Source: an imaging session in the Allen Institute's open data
# A motor cortex neuron that earns the water, then often fires hardest while the mouse drinks

For twenty minutes, one neuron in a mouse's motor cortex controlled a water spout. When the neuron fired, the spout came closer. One might expect such a cell to be most active just before the reward and then to stop. This one did earn the water, often with a modest burst. But on a third of wins it fired again, about three quarters of a second after the water had arrived. These bursts included most of its largest, and came when they could earn nothing and nearly all its recorded neighbours were falling quiet.

The neighbours were mostly concerned with other things. One fired when the spout was pulled away. Several stayed subdued for about ten seconds after each drink, so that each trial began with a trace of the last. Meanwhile the mouse got no better at the task. The session shows a working brain-computer interface built on a cell that seems to keep other duties.

## The circuit and the task

The cells lie 125 micrometres deep in primary motor cortex, in the upper part of layer 2/3. Excitatory neurons in this layer combine input from sensory cortex, thalamus and each other, and pass the result to the deeper neurons that project to the brainstem and spinal cord. In this ten-month-old female mouse, excitatory neurons carried the calcium indicator GCaMP6s, which brightens when a cell fires. Twenty-two cells chosen by the experimenter were followed at about 19 images per second. Activity is given here as the percentage by which a cell's brightness exceeded its resting level.

The mouse sat head-fixed in a tube, so there was no running. Each trial began with the spout withdrawing and a tone sounding. Whenever one cell, the conditioned neuron, brightened past a fixed threshold, the spout stepped forward about a tenth of a second later, faster the brighter the cell. Eleven steps, or 6 millimetres, within ten seconds allowed the next lick to release water. The next trial waited until the cell had been quiet for half a second. The mouse succeeded on 56 of 92 trials, in a median of 5.0 seconds. It seemed to know the routine, since on 82% of rewarded trials it was already licking the spout before the final step. How many days it had trained is not recorded.

Unusually, after each trial, won or lost, the apparatus delivered about two seconds of blue light, during which the cells could not be seen. On rewarded trials the light came on 2.4 seconds after the water, so only the first two seconds of drinking are visible.

The standard result comes from a 2026 preprint by Daie and colleagues, "Functional reorganization of motor cortex connectivity during learning". Across ten mice, success rose by about 23% within 40 trials, and the conditioned neuron increased its activity more than the cells around it. That neuron's activity after reward was attributed to lingering activity from the end of the trial. The measurements below come from this one session unless another source is named.

## The conditioned neuron often has a second, larger burst

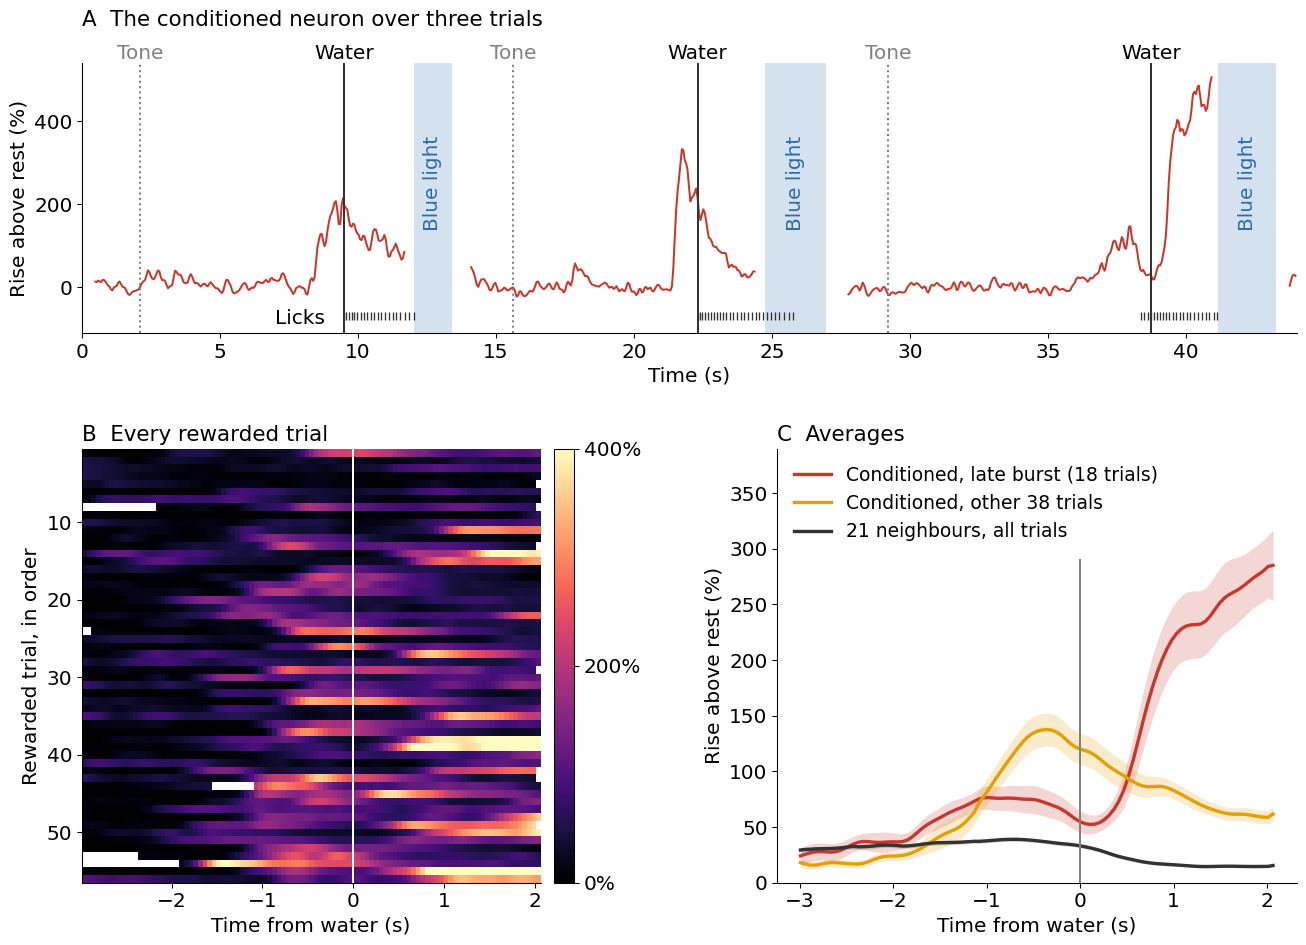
On most rewarded trials the conditioned neuron behaved as expected. It brightened in the second or so before the water and then faded, as in the first two trials of panel A. But on 18 of the 56 rewarded trials it fired afresh during drinking, climbing again by more than its whole resting brightness. These late bursts began a median of 0.7 seconds after the water and peaked at a median of 350% above rest. The activity that had won those same trials peaked at only about 100%, and the late burst was the larger on 17 of the 18. Averaged over all wins, the cell was only slightly brighter during drinking than just before it.

This is new firing. The cell had usually faded a good way before it rose again, and it often stayed bright for a second or more, although its signal normally halves in 0.9 seconds. Very large bursts, meaning a jump of at least 200% within a second, occurred 8.8 times per minute in the first second and a half of drinking, against 1.1 during trials and 0.8 between them. Trials filled far more time, so the counts were similar: 12 during drinking and 11 during trials, where every one brought water. The two seconds starting half a second after water made up a tenth of the usable recording but held 12 of the cell's 20 tallest peaks.

The late burst tended to follow a weak win. On these trials the peak before water was about 100%, against 170% on the others. The mouse had licked the spout more often in the last second, 3.6 times against 1.4, perhaps just because it lingered within reach. The mouse also stopped licking sooner after the water, at 2.4 seconds against 3.3. Licking alone does not explain the burst, because the tongue ran at about seven licks per second whether or not the cell fired.

The brain was displaced more during late bursts, by about 2 micrometres against less than 1 on other rewarded trials. That shift is unlikely to have produced the signal. On the same trials the brain was displaced as far in the second before water, when the cell was much dimmer, and large bursts during trials came with only 0.4 micrometres. The shift does suggest that the animal was moving differently.

My guess is that the late burst accompanies some movement of the jaw, paw or trunk around the spout. It need not be the act that wins trials, since large winning bursts came with a nearly still brain. A pure reward signal fits less well, since the same water evoked the burst on only a third of trials. No body movements other than licks were available to settle this.

## The neighbours fall quiet during drinking

As the mouse began to drink, the other 21 cells fell from an average of 37% above rest in the second before water to 15% between one and two seconds after it (the black line in panel C above). Their average fell on every one of the 56 rewarded trials, and 20 of the 21 cells declined reliably.

Part of this dimming probably belongs to the mesh of axons and dendrites around each cell body, whose light is mixed into these signals. But distinct calcium events, which are more likely to be a cell's own firing, also halved, from 3.0 to 1.5 per cell per minute. Twelve cells produced none in the visible drinking, while two went the other way and produced more as the drink went on. Brain movement is a poor explanation, since the cells also dimmed on late-burst trials, when displacement stayed the same.

Water may not be needed for all of this. After a miss and its blue light, the neighbours also fell, from 39% to 26%. Most of these cells therefore seem to belong to the waiting and trying part of the task. They could be losing their drive when the attempt ends, or local inhibitory neurons could be suppressing them. Either way, the late burst is not part of a general surge among these cells.

## A few neighbours join the useful bursts

The spout's speed followed the conditioned neuron, as it was built to, with a correlation of 0.92. The best neighbour reached 0.37 and most were below 0.2. On the 32 wins that took longer than four seconds, only one of the 21 neighbours was reliably brighter in the final approach than a few seconds earlier. The neighbours produced about as many events in the two seconds before a win as in the middle of a failed trial, 3.0 against 3.3 per minute. The mouse was not winning by a sustained excitation of the whole area.

Yet the cell did not fire alone. It began 27 bursts more than two seconds into a trial, and the neighbours' average rose with 25 of them, by about 12% of resting brightness against the conditioned neuron's 118%. Much of this was a faint shared brightening, perhaps from the surrounding mesh, but three cells rose by 30 to 45%. A brief input probably reaches a small group, in which the conditioned neuron responds most. The late bursts brought no such shared rise.

The cell may have been more closely coupled before the task. In a three-minute recording, its five best partners had an average correlation with it of 0.44, where chance reached about 0.3 at most. But this rested on nine sizeable bursts, and partners picked in one half of that recording reached only about 0.2 in the other. During trials the five averaged 0.11, or 0.01 with drinking and pauses included. Any loosening was present from the first minutes of the task, so a change of behaviour or input is more likely than a change of wiring.

## Winning bursts grew, but success did not

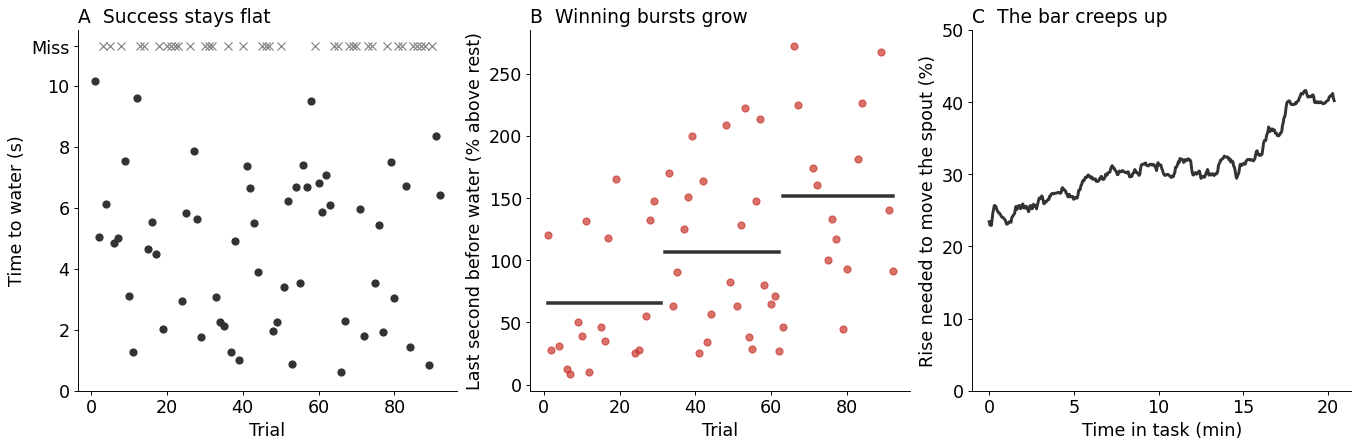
The mouse won 28 of the first 46 trials and 28 of the last 46. By thirds, its success rate was 58%, 74% and 50%, with no reliable trend in either success or time to water. Yet the conditioned neuron's activity in the last second before water more than doubled, from 66% to 107% to 152% above rest (black bars in panel B). Its correlation with trial number, 0.45, was narrowly the strongest of all 22 cells. Late bursts numbered 5 in the first 28 wins and 13 in the last 28, a marginally reliable increase.

This looks like the selective strengthening reported by Daie and colleagues, but a duller process contributes. The cell's resting brightness fell by about 12% over the session, as did that of the typical neighbour, probably through bleaching or a slow change in the optics. The threshold stayed fixed. The rise needed to move the spout therefore grew from about 24% to about 41% (panel C). Early on, the quiet cell's small fluctuations exceeded threshold 8% of the time, against 3% in the last third. Weak trials that would once have been wins could now become misses, which by itself raises the average size of a winning burst. Wins with peaks below 120% fell from 9 in the first third to 2 in the last, while the peaks of stronger wins did not grow.

Measures that do not depend on winning show a smaller change. The cell spent 7%, 13% and 12% of the three thirds at more than twice its resting brightness, but it had already spent 11% of its time there before the task. Its average activity per trial showed no reliable trend. Nor was the dimming hiding much improvement: by a rough estimate, steady brightness would have rescued about 4 of the last 15 misses, bringing success back to around its starting level. The cell's large bursts may have become more frequent, then, without clearly coming under better control.

## One cell announces that the spout has gone

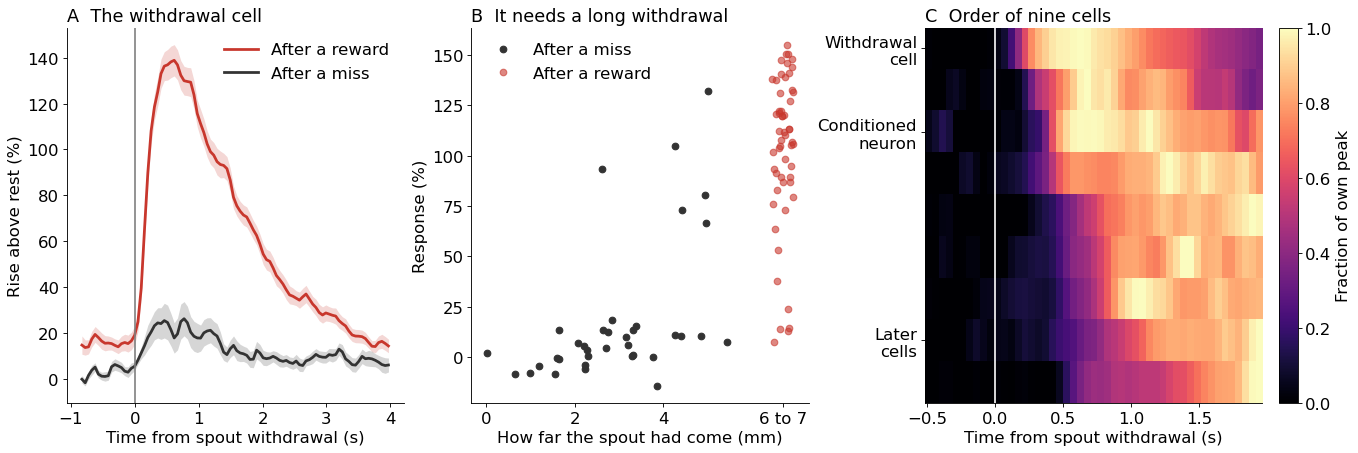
The most dependable response in the field belonged to a neighbour that fired at the start of a trial. It looked like a response to the tone, except that it depended on the trial before. After a reward the cell responded on 49 of 55 trials, with a mean rise of 103%. After a miss it responded on 6 of 36, with a mean of 18%. The tone was the same in both cases.

What differed was the spout. After a win it withdrew from right at the mouth, and after a miss from wherever it had stalled. The misses thus separate distance from reward. When the spout had advanced more than 4 millimetres without paying out, its withdrawal triggered the cell on 5 of 9 trials. When it had advanced less, the cell responded on 1 of 27. Water was not required, and neither was licking, which had ended before 54 of the 55 withdrawals that followed a reward. The cell showed no reliable rise as the spout approached, and its response did not weaken over the session. Brain movement at these moments was typically under half a micrometre.

The likeliest cause is touch or vibration, as the nearby spout assembly sweeps back past the whiskers. In the published version of the task, a pole on the spout lets the whiskers sense its position, and somatosensory cortex is known to project to the upper layers of motor cortex. The sound of a longer motor movement, or a quick flinch, could also explain it.

On average, this cell led eight others (panel C). It reached half its peak about 0.2 seconds after the withdrawal began, just as the tone came on. A second cell that favoured trials after a reward followed at 0.3 seconds. The conditioned neuron and one other came at 0.4 seconds, and five more between 0.7 and 0.9 seconds. The order was similar in alternate trials, with a rank correlation of 0.80. It was no fixed chain, however: each follower responded clearly on fewer than half of the trials, and the last five had no dependable order.

The start of a trial thus gave the conditioned neuron a push, mainly after a reward. It began bursts about 10 times per minute in the first 1.5 seconds, against roughly 4 to 6 later, though the rule that it start from quiet may exaggerate this. Its early response was also somewhat larger when the withdrawal cell's was larger, with a correlation of 0.34. The order suggests a sensory event spreading into a motor response, but does not show that one cell drives the next.

## A reward leaves a mark for about ten seconds

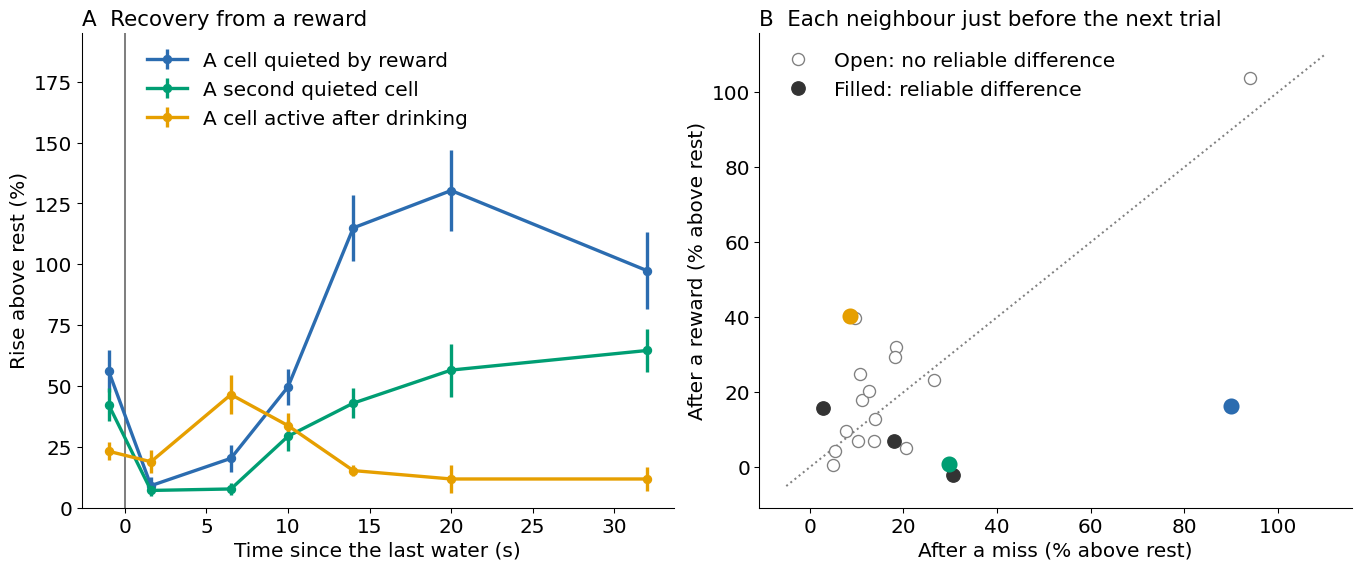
The next trial began about seven seconds after water, and some cells had not yet recovered. Just before the tone, 6 of the 21 neighbours differed reliably according to the previous outcome. Four were less active after a reward and two were more active. The clearest stood at 16% above rest after a reward and 90% after a miss. It was nearly silent during drinking, still low five to eight seconds later, and back at 115% only after 12 to 16 seconds (blue in the figure). Another cell did the reverse, peaking five to eight seconds after the water, when the mouse had usually finished licking. These differences far outlast the indicator, whose signal in these cells halves in under one and a half seconds.

Together, the neighbours' activity before the tone identified the previous outcome on 87% of held-out trials, where chance rarely exceeded 60%. At that moment the spout's position still differed between wins and misses, so the cells could have been sensing the present situation. However, in attempts still running four to six seconds later, after the spout had been reset, the previous outcome could be read on 70% of trials. Chance there rarely exceeded 64%, and the withdrawal's aftermath may contribute.

The mark had no detectable consequence for performance. The same activity predicted the coming outcome on only 53% of trials. The mouse won 64% of trials after a win and 56% after a miss, a difference well within chance. Levy and colleagues (2020) described outcome signals in mouse motor cortex that carry into the next trial, so the persistence has a precedent. Here it need not be a dedicated memory. A slowly fading change of posture, mouth movement or arousal after drinking would produce the same pattern.

## What remains open

The blue light is the largest unknown. It belonged to a photostimulation protocol, and the mouse had received two cortical injections, but neither their contents nor the light's target is recorded. Its duration, 0.8 to 3.3 seconds, was similar after wins and misses. Longer light was followed by slightly more activity in the conditioned neuron on the next trial, with a correlation of 0.22. That was one marginal result among several comparisons, and the effect on success was not reliable. With no light-free trials, the session cannot say whether the light held back learning. It cannot have directly triggered the late bursts or the quieting at the drink, which both began before it came on.

These are also 22 hand-picked cells in one mouse, so the fractions describe this sample and not layer 2/3 as a whole. Within the sample, one cell marked the spout's departure, several were active while the mouse waited, and a few fired during or after the drink. The interface gave one of them control of the spout. That cell did the job well enough to win six trials in ten, while much of its strongest firing came after the job was done.

